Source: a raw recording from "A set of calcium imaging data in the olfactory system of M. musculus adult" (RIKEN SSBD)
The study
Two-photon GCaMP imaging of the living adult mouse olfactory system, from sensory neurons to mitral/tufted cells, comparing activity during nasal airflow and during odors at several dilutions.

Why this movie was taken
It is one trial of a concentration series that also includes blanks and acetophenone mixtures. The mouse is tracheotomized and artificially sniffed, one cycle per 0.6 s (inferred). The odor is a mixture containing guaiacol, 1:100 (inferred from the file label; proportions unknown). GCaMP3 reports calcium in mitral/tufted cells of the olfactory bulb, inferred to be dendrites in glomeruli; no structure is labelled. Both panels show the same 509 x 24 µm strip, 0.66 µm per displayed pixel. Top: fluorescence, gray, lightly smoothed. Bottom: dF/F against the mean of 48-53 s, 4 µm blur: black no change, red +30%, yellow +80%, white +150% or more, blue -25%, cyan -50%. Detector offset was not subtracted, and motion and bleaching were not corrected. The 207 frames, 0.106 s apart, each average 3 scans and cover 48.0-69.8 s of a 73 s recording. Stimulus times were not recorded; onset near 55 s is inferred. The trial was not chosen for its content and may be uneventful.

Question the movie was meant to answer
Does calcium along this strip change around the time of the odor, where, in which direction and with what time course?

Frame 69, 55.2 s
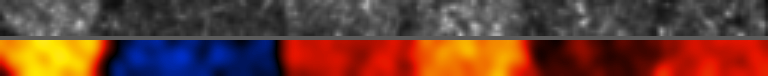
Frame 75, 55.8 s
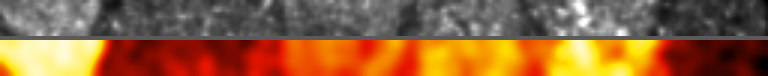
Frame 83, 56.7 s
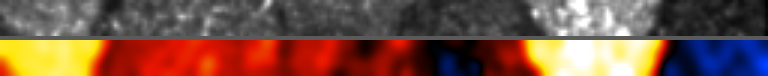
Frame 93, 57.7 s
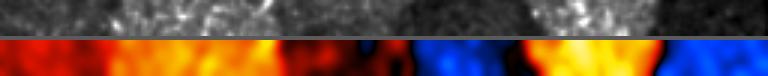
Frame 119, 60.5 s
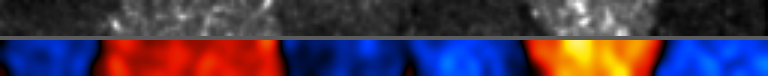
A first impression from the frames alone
One glomerulus reverses from suppression to sniff-by-sniff excitation while odor continues. G2 sits at about -11 to -15% at 55.2-55.5 s while both neighbours are excited, swings to about +20% by 55.8 s, returns near baseline, and then reaches about +45% at 56.5 s and +60% on each sniff from 57.1 s. The blank trial does not show the early dip. Fast inhibition followed by slower or accumulating receptor input is plausible, as is a brief loss of airflow-driven input. The whole block changes sign together within one or two sniffs, so its sign at one moment does not classify it.

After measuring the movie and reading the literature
Glomerulus skips first odor sniff, then responds
When a strong odor arrived, one unit of the mouse smell centre lost most of its usual airflow signal for one sniff and then responded strongly; at weaker doses the later response shrank, and at the weakest it stayed below baseline, so the switch depends on odor strength.

What cannot be tested here comes first: odor timing and concentration were not recorded, sensory input was not imaged, no drug was applied, and each condition was seen once in one mouse. Cause and mechanism are therefore inference.

What is seen. Before odor, this strip of mitral/tufted dendrites follows every sniff of clean air. At about 55.1 s G1, G3, G4 and G6 rise, but G2 misses its airflow rise and sinks to -15% at 55.5 s. One sniff later it is above baseline, and it reaches +57% at 57.1 s. The first reader's numbers are correct.

The dip is real. In the first odor sniff G2 rises by 1.5 points where baseline sniffs average about 14. It spans all columns of the block, with shifts of at most 0.2 pixel. Scan averaging, blur and the fixed baseline could not remove one sniff from one block while its neighbours brighten.

It repeats in 4 of 4 odor movies (mean residual -11.9, -11.2, -11.2, -9.1; baseline never below -2.1) and not in the 1 blank (-1.3). It moves with each trial's own onset. The reversal is narrower: clear in 2 of 4, both 1:100 and possibly the same stimulus; late and weak at 1:300; absent at 1:900. So this is a concentration-dependent switch, and the first reader was right that sign at one moment does not classify the glomerulus.

Measurements against my reading. The first-sniff dip is not fully independent of dose, being shallower at 1:900. The fall is no faster than an ordinary exhalation fall, so active inhibition is not shown. G5 dips first in the three Acp movies but not in this one. The blank has one slightly deep trough.

Explanation, about 50%: G2 is weakly driven, the first inhalation is effectively weak for it, and its airflow signal is withheld until later sniffs exceed threshold. Inhibition from other glomeruli and reduced sensory drive predict the same trace. Published work points both ways: suppression usually accompanies reduced glutamate (PMC8059884), survives GABA-B block (PMC8578712), and early glomeruli suppress outputs of later ones (PMC12236928).

The nearest opened paper, PMC11908152, already names glomeruli that go from suppression to excitation with rising concentration. What remains new is the one-sniff loss of the airflow response inside a trial. The probable source paper (recalled, unopened) may plot this trial. Decisive tests: sensory-axon or glutamate imaging with an odor trace, sniff-aligned repeats at each dilution, and local GABA-receptor block.

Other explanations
1. Fast inhibition, then summation or recruitment of drive at constant concentration (about 30% as the cause of growth; first reader's version). For: growth over about 5 sniffs at 1:100. Not separable without an odor trace.
2. Reduced sensory drive in the first sniff, by antagonism or suppression of G2's airflow-driven sensory neurons (about 40% as the withholding mechanism). For: passive fall; PMC8059884 finds calcium suppression nearly always with glutamate suppression. The slightly shallower dip at 1:900 fits a dose effect of either antagonism or inhibition, so it does not decide.
3. Global loss of airflow for a sniff (under 5%). Against: G1, G3, G4 and G6 rise then, and G2's own rise is 11.4 in the blank.
4. Sniff trough or phase shift (under 2%). Against: matched-window test; phase in this movie 158 deg before and during odor.
5. Motion, scatter, display or averaging (under 3%). Against: shift at most 0.2 px, scatter has the wrong sign, all sub-blocks agree.
6. Valve or pressure artefact (under 5%). For: the blank has a brief positive bump in G1, G4, G5 and G6 in the matched sniff. Against: G2 does not dip in it.

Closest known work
Nearest opened: PMC11908152. M/T glomeruli in awake mice at 5 concentrations, acetophenone included; a named 'DI' class is suppressed at low and excited at high concentration. Same: G2 across dilutions. Differs: amplitude in a 1.2 s window, model without temporal dynamics. Left as new: the sign change from one sniff to the next within a trial, as loss of an odorless airflow response.
PMC8059884 (opened): slowly increasing glutamate responses in weakly responsive glomeruli at high concentration; 3.5% of pairs biphasic (order not stated in the passages read). Differs: no one-sniff omission of an airflow response in the passages read.
PMC12236928 (opened): cells of later-activated glomeruli are suppressed by earlier-activated ones, within a sniff.
PMC8578712 (opened): M/T suppression persists after GABA-B block.
PMC6597857 (opened): inhalation-linked suppression is sparse.
PMC3610170 (opened): sniff-number amplitude tables, no matching case in the passages read.
PMC7335155 (abstract only): antagonism is widespread in sensory neurons.
Papers were read by passage, not in full.

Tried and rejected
Motion, duplicate frames, saturation, trough and phase shift rejected. Fall rate as a sign of active inhibition: no support. Equal first-sniff depth at all dilutions: rejected as stated. G5 as a second case in this movie: rejected. The decay ratio at 1:900 was unusable because no post-odor floor is reached. Processing: frames average 3 scans (0.106 s, about 6 per sniff), which blurs timing to about 0.1 s but cannot remove one sniff in one block while its neighbours rise; the 48-53 s baseline is a fixed divisor and cannot reverse sign within a sniff; the excerpt starts 7 s before odor, ample for the template. Un-subtracted offset shrinks the percentages, so amplitudes are lower bounds and signs are safe. Gray values are not compared between movies in the matched test.

